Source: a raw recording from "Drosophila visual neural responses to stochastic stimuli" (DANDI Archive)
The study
The authors image neurons of the motion-detection circuit in the optic lobe of living fruit flies during visual stimulation. They alter ion channel expression in single cell types to ask how input timing sets the speed tuning of direction-selective T4 and T5 cells. Mi1 is an excitatory medulla input to T4.

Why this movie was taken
It is one recording of many, from a female control fly (Mi1_ArcLD, no manipulation listed); other flies in the collection express the sodium channel NaChBac in Mi1. Two-photon imaging (930 nm); a single grey panel shows fluorescence of the voltage indicator ArcLight in Mi1, which dims slightly on depolarisation. Voltage signals may be too small to see. The stimulus shown during this clip is not stored; horizontal stripes or uniform flicker are probably stray stimulus light. The clip is an excerpt (raw frames 2129-2908 of 8497), four frames averaged into one, about 0.31 s per movie frame, 0 to 59.69 s, assuming 13 Hz (the series header says 3 Hz, taken as an error). Frames appear already motion-corrected, which can leave black margins and jumps; 1 px smoothing, fixed contrast, gamma 0.8, enlarged 2x. Scale not recorded; the view may be rotated or mirrored. No structures are labelled.

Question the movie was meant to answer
How does the membrane voltage of Mi1 neurons in control flies change over time during visual stimulation?

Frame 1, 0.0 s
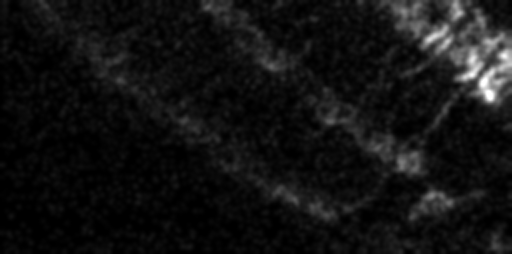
The system is a set of Mi1 neurons, columnar cells that repeat across the medulla of the fly's optic lobe, roughly one for each point in visual space. From other work, each Mi1 takes lamina input, chiefly from L1, which inhibits it, so Mi1 depolarises when light increases; that sign change needs both glutamatergic and GABAergic inhibition spread over several synapses (PMC6845231). Its neurite runs through the medulla, with arbors in layers M1, M5 and M9/10, and the deepest terminals, probably cholinergic, excite T4 dendrites (PMC5435463). T4 compares this input with differently timed neighbouring inputs, so Mi1's kinetics help set its speed tuning. This control fly carries ArcLight without listed NaChBac, giving baseline graded voltage against which added sodium conductance can be judged.

The frame shows a strongly labelled band and two fainter, roughly parallel bands, joined in places by thin neurites running across the layers. These bands are probably the three Mi1 arbor strata, with the middle one M5; without a labelled axis I cannot say which outer band is M1 and which M9/10, and somata could contribute to the brightest one. The clumps within the middle band probably mark individual columns. Uneven brightness mainly reflects how much ArcLight-bearing membrane lies in the plane, not voltage. Mi1's present voltage cannot be read from one frame; depolarisation would appear as slight dimming over time.

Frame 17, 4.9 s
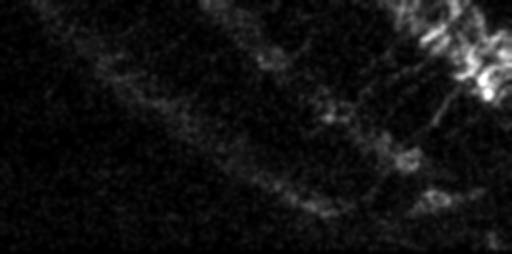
Over these five seconds the Mi1 population shows no voltage change that I can separate from noise. The brightest, middle and outer strata have the same mean fluorescence in the first and second halves to within about 1 to 2%, so neither a large, sustained depolarisation nor a hyperpolarisation is evident. That does not mean the cells are silent. In other work Mi1 signals with graded potentials, and its response to a brief flash peaks and decays within a few tenths of a second. ArcLight dims by 30 to 40% for a 100 mV depolarisation in cultured cells (PMC4242678), so a graded change of some 10 mV would dim it by only a few percent, and averaging over 0.31 s would blunt brief ones further.

The thin neurites between the strata fade and return from frame to frame, but no more than the few photons from so little membrane would make them. Averaged over the five seconds, each keeps one path, and several parallel processes are present at once between the brightest and middle strata. They are therefore stable parts of the tissue, which supports the reading of columnar Mi1 processes linking the layers. The tissue does jitter sideways, by a fraction of a neurite's width.

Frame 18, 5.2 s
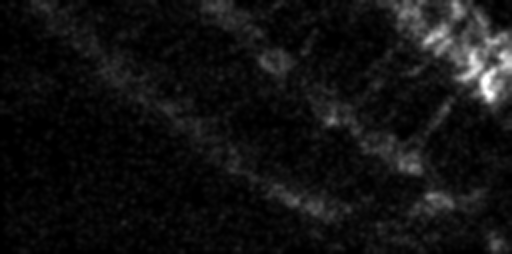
Mi1 voltage again shows no resolvable change over this single step of about 0.3 s. A depolarisation shared by neighbouring columns should dim their membranes together while leaving their shapes intact, and the 2 to 5% differences between the two frames lie within the usual scatter from one frame to the next. The brightest layer does look redrawn: a hooked profile and the round spot below it at 4.9 s become one elongated profile at 5.2 s. Neurites do not remodel this much and this fast. The layer has slid sideways by a fraction of a neurite's width, and once that slide is allowed for, the remaining difference is no larger than photon noise, so there is no need to suppose that different membrane has entered the section.

The thin neurite running toward the middle stratum stays on its path with only patchy fading, as few photons would produce. The fainter strata remain in place. Any graded Mi1 response here is therefore smaller than the noise of a single frame, and would need averaging over an arbor and over stimulus repeats to recover.

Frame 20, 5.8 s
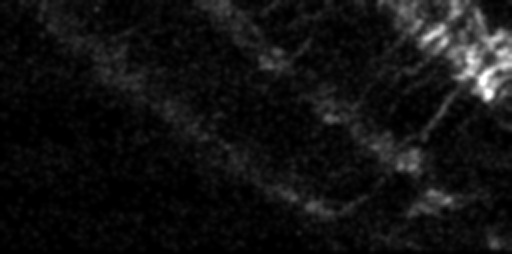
The Mi1 cells most likely keep their voltage within the noise here, and their wiring stays the same while photon noise decides how much of it a single frame shows. A thin process joining the end of the faint outer stratum to the middle one is barely visible at 5.5 s and distinct by 5.8 s, and the neurite from the brightest layer looks more continuous. Averaged over the seconds so far, both are unbroken: the outer process curves up to the middle stratum, and the neurite from the brightest layer reaches the same place from the other side, as expected if Mi1 axons span all three strata, though I cannot tell whether they belong to one cell.

Growth would not fill in a whole process in 0.6 s. Hyperpolarisation brightens ArcLight, but only by a few percent, not from near background, and the attached arbors show no clear matching rise. In the brightest layer, the hook and round spot seen at 4.9 s reappear as the layer slides back to its earlier position, which confirms that their brief change was sideways movement.

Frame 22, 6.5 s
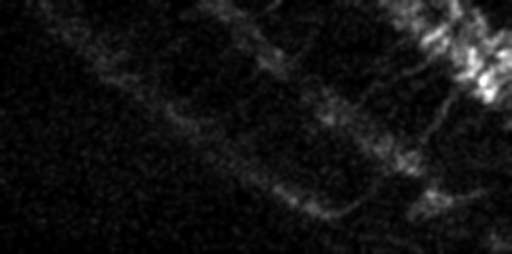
The Mi1 population still shows no voltage change that stands out from noise, but more than one column's axon-like process can now be followed. A second neurite, broken at 5.8 s, becomes nearly continuous from the brightest layer toward a different middle-stratum clump, and a process leaving the clump at the end of that stratum also looks sharper. Meanwhile the neurite described earlier looks fainter, and the hook in the brightest layer loses its arc as the layer again slides slightly sideways.

Neighbouring columns can differ in voltage because each samples its own point in visual space. Even so, ArcLight's range of a few percent cannot make one neurite emerge from background. Photon noise can: averaged over the seconds so far, the second neurite is present all along, and so is another, fainter process running from the brightest layer between it and the clearest one. A tilt that trades one column's membrane for another's is therefore not needed. Separate links meeting different clumps strengthen the reading of the middle clumps as columnar arbors, probably in M5.

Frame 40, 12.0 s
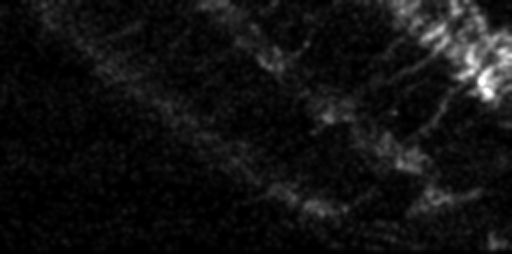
The Mi1 population shows no lasting voltage shift until the last half-second of this interval. Mean fluorescence of every stratum is level to about 1% between 6.5 and 11.4 s; the brightest layer then reads about 4% lower at 11.7 and 12.0 s, without a clear match in the fainter strata. Dimming is the direction of depolarisation, but it starts just as the sideways jitter of the tissue lessens, so movement is an equally good explanation. If the fly is watching a stochastic stimulus, as the dataset title suggests, each Mi1 would probably fluctuate briefly around a steady mean, and its kinetics would emerge only by correlating fluorescence with the stimulus.

The clearest neurite leaving the brightest layer stays on one path to its middle-stratum clump throughout, with several roughly parallel neighbours, of which at least two others are visible at 12.0 s. That repetition fits axons of neighbouring Mi1 columns. Single frames make these neighbours and the outer-stratum link seem to come and go, but averaged over the interval all of them are complete, so the flicker is photon noise and not growth, voltage or tilting of the tissue.

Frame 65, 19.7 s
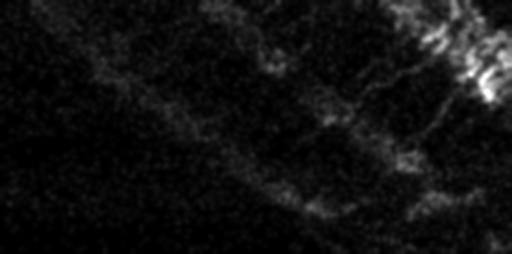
The Mi1 population does change its mean fluorescence here: from 12.5 to 16.5 s the brightest layer is about 6% dimmer than at 8 to 11.5 s, the middle stratum about 4% and the outer about 5%. By 17 to 20 s the brightest layer has regained about 2%, and the outer stratum may have regained some too. A shared dimming lasting seconds is what a sustained depolarisation would look like, and by the indicator's response in cultured cells (PMC4242678) it would need roughly 10 to 20 mV. But it began as the tissue stopped jittering sideways and settled, and it only partly reverses, so a small change in focus plus bleaching could also produce it. I cannot choose between them.

The wiring is unchanged. Averaged over these seconds, the second neurite runs unbroken from the brightest layer to its own middle-stratum clump, and the outer-stratum link curves up to the place that the clearest neurite reaches from the other side. Seeing both halves together strengthens the idea of a columnar Mi1 path through all three strata, though one cell is not proven. Along such a path, voltage set by inputs in the outer medulla would probably spread to the terminals that drive T4.

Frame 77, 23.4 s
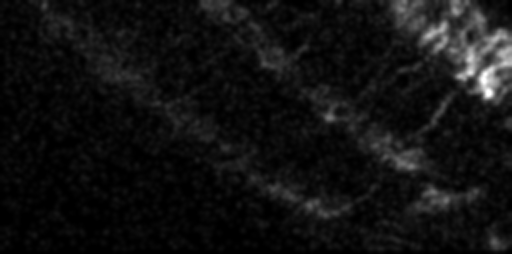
The Mi1 population shows no further coordinated dimming in these 3.7 seconds: each stratum is level to within about 1 to 2% between the first and second halves. The brightest layer, however, is now about 7% below its level in the first five seconds, and the fainter strata about 4%. Such a slow decline could be bleaching, drift of focus or a gradual depolarisation, and brief graded responses remain unresolved.

The columnar path through the three strata is well supported. Averaged over the interval, the process from the faint outer stratum reaches the middle stratum where the clearest neurite arrives from the brightest layer, even though single frames show it complete only at times. One Mi1 axon is likely, though unproven. The second neurite and a parallel neighbour are also continuous in the average, so their apparent breaks are photon noise rather than axons passing in and out of focus.

The hook in the brightest layer seems to split at 20.3 s, but no more than noise allows, and sideways jitter is smaller than in the first eleven seconds. That layer consists mainly of elongated, folded profiles rather than round membrane rims, which favours arbors over somata as its main source of ArcLight signal.

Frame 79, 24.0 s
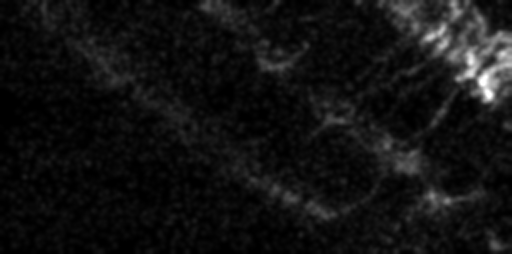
The Mi1 cells show no voltage change I can resolve in this 0.6 s. One middle-stratum clump that was diffuse at 23.4 s looks like a thin, cup-shaped neurite at 24.0 s, yet its total fluorescence does not fall, and the change in its pattern is only slightly beyond what photon noise gives. Averaged over the preceding seconds, this arbor has the same cup, with a spot above it and a process rising from one side. The cup is therefore probably its real, steady shape, which a noisy frame shows more or less clearly. A loop in the brightest layer that closes at 23.7 s and splits again by 24.0 s is likewise within noise.

The neighbouring clump's fine process, angling toward the faint outer stratum, is also present in the average of earlier frames, so it has not newly entered the section. It may be the matching link of another column, but it ends well before reaching the outer stratum.

The curved process from the outer stratum reaches the middle stratum at 23.7 s and remains traceable at 24.0 s, with the clearest neurite approaching from the other side. This again favours one columnar Mi1 path.

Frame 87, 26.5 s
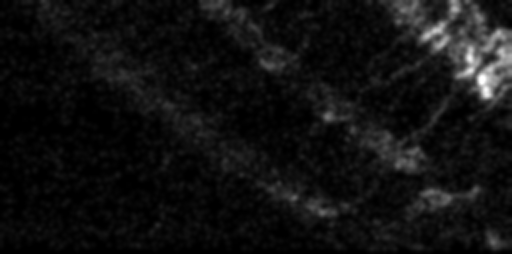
The Mi1 population still shows no coordinated change over these 2.5 seconds: the strata are level to within about 2% between the two halves, so any graded responses stay within noise. The middle-stratum arbor that looked like a cup at 24.0 s appears as a diffuse clump by 24.3 s and a small ring by 26.5 s, but its total fluorescence holds and these differences are what few photons would produce from one unchanging arbor. They are evidence neither of voltage nor of remodelling.

By 26.5 s another process leaving the end of the brightest layer is easier to see. It is faintly present in the average of the earlier seconds too, so it is a standing part of the tissue. It runs roughly parallel to the clearest neurite and heads toward the region between the last two middle-stratum clumps, and is probably the axon of the next Mi1 column, although its target is not visible. The clearest neurite keeps its path to its clump, and the link from the outer stratum, patchy in single frames, is continuous in the average.

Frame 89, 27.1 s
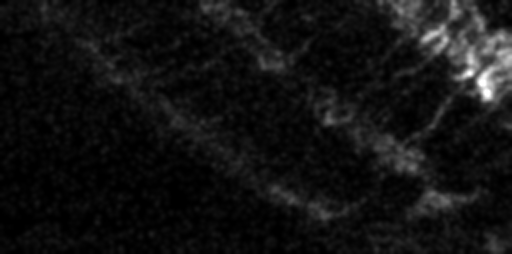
The Mi1 population shows no sustained voltage change in this 0.6 s. The strata differ by a few percent between 26.5, 26.8 and 27.1 s, with no consistent dimming at 26.8 s beyond the usual scatter. The tissue slides sideways to its largest offset at 26.5 s, still only a fraction of a neurite's width, and returns by 27.1 s. The fading and return of the second neurite over these frames is what photon noise gives. A small response could be hidden here, but nothing points to one.

By 27.1 s the clearest neurite is nearly continuous from the brightest layer into its middle-stratum clump, which supports its reading as a columnar axon. Faint, roughly parallel strands also appear between the outer and middle strata, away from the link already described. They are close to noise in this frame, but averaged over the movie so far they stand out as several evenly inclined processes leaving the outer stratum, so they are probably the matching segments of other Mi1 columns.

The process that leaves the end of the brightest layer seems to head beside the last clump's short process, not to meet it, so pairing the two would be doubtful.

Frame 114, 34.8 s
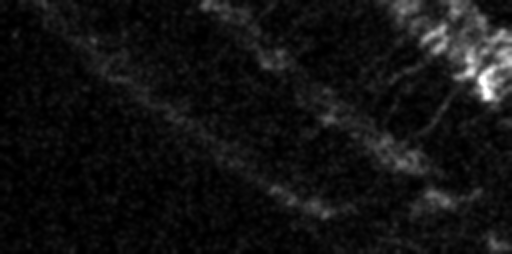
The Mi1 population is dimming slowly instead of holding a steady mean. Within these 7.7 seconds the strata fall by only about 2%, near the noise, but at 30 to 35 s the brightest layer is about 9% below its first five seconds, the last middle-stratum clump about 7%, the outer stratum about 5% and the middle about 4%. Bleaching or slow focus drift could do this, and a gradual depolarisation cannot be excluded. Fast graded responses remain unresolved.

The section gives a fuller view of column spacing. A thin process between the second neurite and the clearest one is easy to see at 33.5 s, and its lower part is traceable at 34.8 s. Averaged over the interval it is a separate, continuous process from the brightest layer to the middle stratum, offset from the second neurite along its whole length. It is therefore probably another column's axon and not a branch or an angled continuation. The clearest neurite holds its path into its clump. The faint strands between the outer and middle strata are lost in single frames but persist in the average, which strengthens my reading of them as axon segments of other columns.

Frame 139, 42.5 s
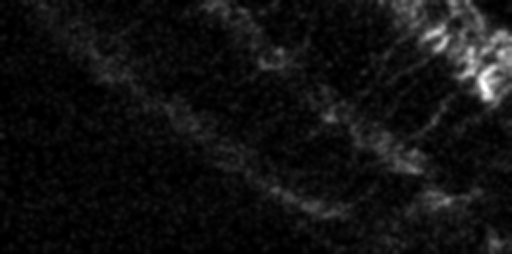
The Mi1 population keeps dimming slowly: by 38 to 43 s the brightest layer is about 13% below its first five seconds, the outer stratum and the last clump about 7 to 8%, and the middle stratum about 4%. The loss is gradual and uneven, which fits bleaching plus a slow change of focus better than one shared depolarisation, and small graded responses remain unresolved.

Slow drift through the tissue is now visible in the wiring. Averaged over these 7.7 seconds, the end of the outer-stratum link nearest the middle stratum has lost about half of its strength since the first ten seconds, and a fine side branch that met the second neurite at its bend has nearly gone, while the clearest neurite's last stretch into its clump and the short process on the far side of the second neurite's clump have strengthened. Such gains and losses over tens of seconds differ from the frame-to-frame flicker, which is photon noise.

The second neurite and a roughly parallel neighbour are both present throughout, so they are two separate processes and were not sampled in turn. The process between the second and clearest neurites also persists, supporting a stable axon there.

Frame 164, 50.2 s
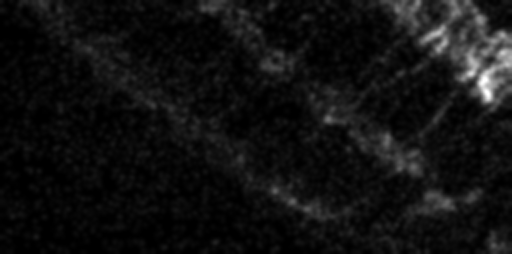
The Mi1 population continues its slow dimming, with the brightest layer falling about 2% within this interval and standing about 15% below its first five seconds, against about 8% for the outer stratum and 6% for the middle one. The outer stratum looks thinner along its middle part at 50.2 s, but its brightness there matches 42.5 s within noise, so this is not a local response. Brief graded responses remain unresolved.

The axon paths are clear. At 47.7 and 50.2 s the second neurite and its parallel neighbour are traceable together, and averaged over the interval they stay apart all the way from the brightest layer to the edge of the middle stratum. They draw closer on the way, so they could serve neighbouring columns, or join out of plane. The clearest neurite reaches from the brightest layer to its clump throughout, and the apparent loss of its last stretch at 50.2 s is photon noise.

One middle-stratum arbor looks like a cup, a compact clump and a ring in turn. Its fluctuations are no larger than those of evenly labelled tissue, so this is one arbor seen through noise, with no sign of remodelling.

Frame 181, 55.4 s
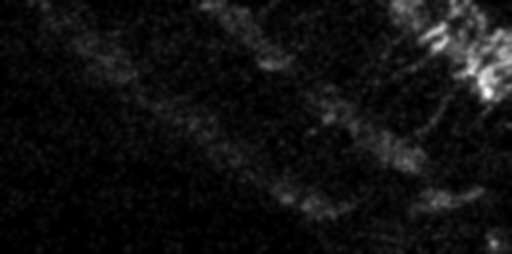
The Mi1 population begins to dim a little faster: from 50-53 s to 53-55.5 s the outer stratum falls about 5%, the middle about 3% and the brightest layer about 2%, each only two to three times its uncertainty. At 52.6 s every stratum brightens together for one frame, by about 7 to 8%, and the unlabelled background brightens too, so added light explains that better than a hyperpolarisation. The small dimming after it could be a shared depolarisation or a change of focus, and brief graded responses remain unresolved.

A second columnar path gains support. The middle-stratum clump that the second neurite approaches has a short process on its opposite side, pointing toward the outer stratum. It is clear at 51.1 s, and although patchy in single frames it is present in the average of every interval, somewhat stronger now than at the start. This is probably the outer-stratum-side axon segment of another Mi1, though it never bridges the gap.

The clearest neurite still reaches its own clump in the average of these seconds, and its apparent losses by 55.4 s are photon noise, as is the changing continuity of the last clump's short process.

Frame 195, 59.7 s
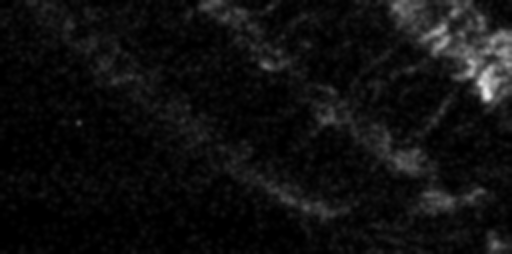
The Mi1 population ends the clip dimmer, with the fastest lasting fall of the movie. From 53-55.5 s to the last three seconds the brightest layer loses about 10%, the middle stratum and last clump about 4% each and the outer stratum about 2%, with no recovery by 59.7 s. The direction is that of a depolarisation, but by the indicator's response in cultured cells (PMC4242678) 10% would need roughly 25 to 35 mV, a lot for seconds. The loss is also patchy: parts of the brightest layer fall by 16% while another does not dim, and the clearest neurite weakens by about a fifth while the second neurite's parallel neighbour does not. Movement through the focal plane therefore explains at least part of it, although fine detail stays as sharp as before, and a shared voltage component cannot be ruled out. Resolving one would need arbor-averaged fluorescence aligned to the stimulus.

The second neurite and its neighbour are both traceable at 57.5 s, and in the average they stay apart up to the middle stratum, supporting two separate axons. The faint strand seen at 57.5 s between the second and clearest neurites is the same separate process as before, present in every interval, so it is probably a third axon. The outer-stratum link has lost most of the end that met the middle stratum, as slow drift would produce.

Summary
Mi1 neurons repeat across the medulla, one per column. From other work, L1 inhibits Mi1, which depolarises to light increments through several inhibitory synapses (PMC6845231), and the signal passes along its axon to deep terminals that excite T4, so Mi1's kinetics help set T4's speed tuning. Here ArcLight outlines three strata, probably the Mi1 arbor layers, joined by thin axon-like processes.

The strata dim together over the minute. From the first to the last five seconds the brightest layer loses about 20%, the outer stratum 12% and the middle one 9%. The fall is mostly slow, with two faster parts: 4 to 6% in all three strata at about 11.5-13 s, partly recovered by 17-20 s, and about 10% in the brightest layer and 2 to 4% in the others after 55 s, unrecovered at the end.

The wiring is stable from second to second. Neurites and arbors flicker in single frames no more than photon noise predicts, and averages over each interval show the same processes. Over tens of seconds the section drifts: the inner end of the outer-stratum link weakens and a side branch disappears, while other processes strengthen. In the averages the curved link and the clearest neurite meet at the middle stratum, so one columnar path through all three strata is likely.

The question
The movie does not settle how Mi1 voltage changes over time. It does contain coordinated dimming, the direction of depolarisation, but the cause is open. ArcLight dims 30 to 40% per 100 mV in cultured cells (PMC4242678), so the dip near 12 s would need some 10 to 20 mV and the late fall in the brightest layer 25 to 35 mV. The first begins as the tissue stops jittering, the second is patchy, with some membrane not dimming at all, and the slow decline could be bleaching plus focus drift. Three other control flies changed by only 2 to 4% over a minute, so the decline is not a general feature of control Mi1. Graded responses lasting tenths of a second would change ArcLight by a few percent at most, close to the 2 to 3% scatter of a whole stratum from frame to frame, and no stimulus record is available to align to. Their absence from view is not evidence of silence. An answer needs unaveraged traces from single arbors, correlated with the stimulus, with focus tracked, and matched NaChBac flies.

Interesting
1. The process from the outer stratum curves toward the middle stratum, whereas the clearest neurite approaches from the other side more directly. Mi1 axons may bend between layers here, perhaps near the edge of the medulla. The curve is clear, but its cause and single-cell identity are uncertain. Sparse labelling with a z-stack would test both.

2. One stratum is far brighter than the others throughout, and it also loses the largest fraction of its fluorescence. Its arbors may pack more membrane, ArcLight may be distributed unevenly, or this layer may be more sensitive to focus. The difference would bias where voltage is best measured. Co-expressing a membrane-bound red marker and identifying the layers would separate these.

3. At least three roughly parallel processes, the second neurite, its close neighbour and a fainter one beside the clearest neurite, run separately from the brightest layer to the middle stratum in every interval. I favour axons of different columns over branches of one cell, though the second neurite and its neighbour draw close before the middle stratum and could join out of plane. Multicolour stochastic labelling or tracing in a connectome would decide, and separate receptive fields would support different cells.

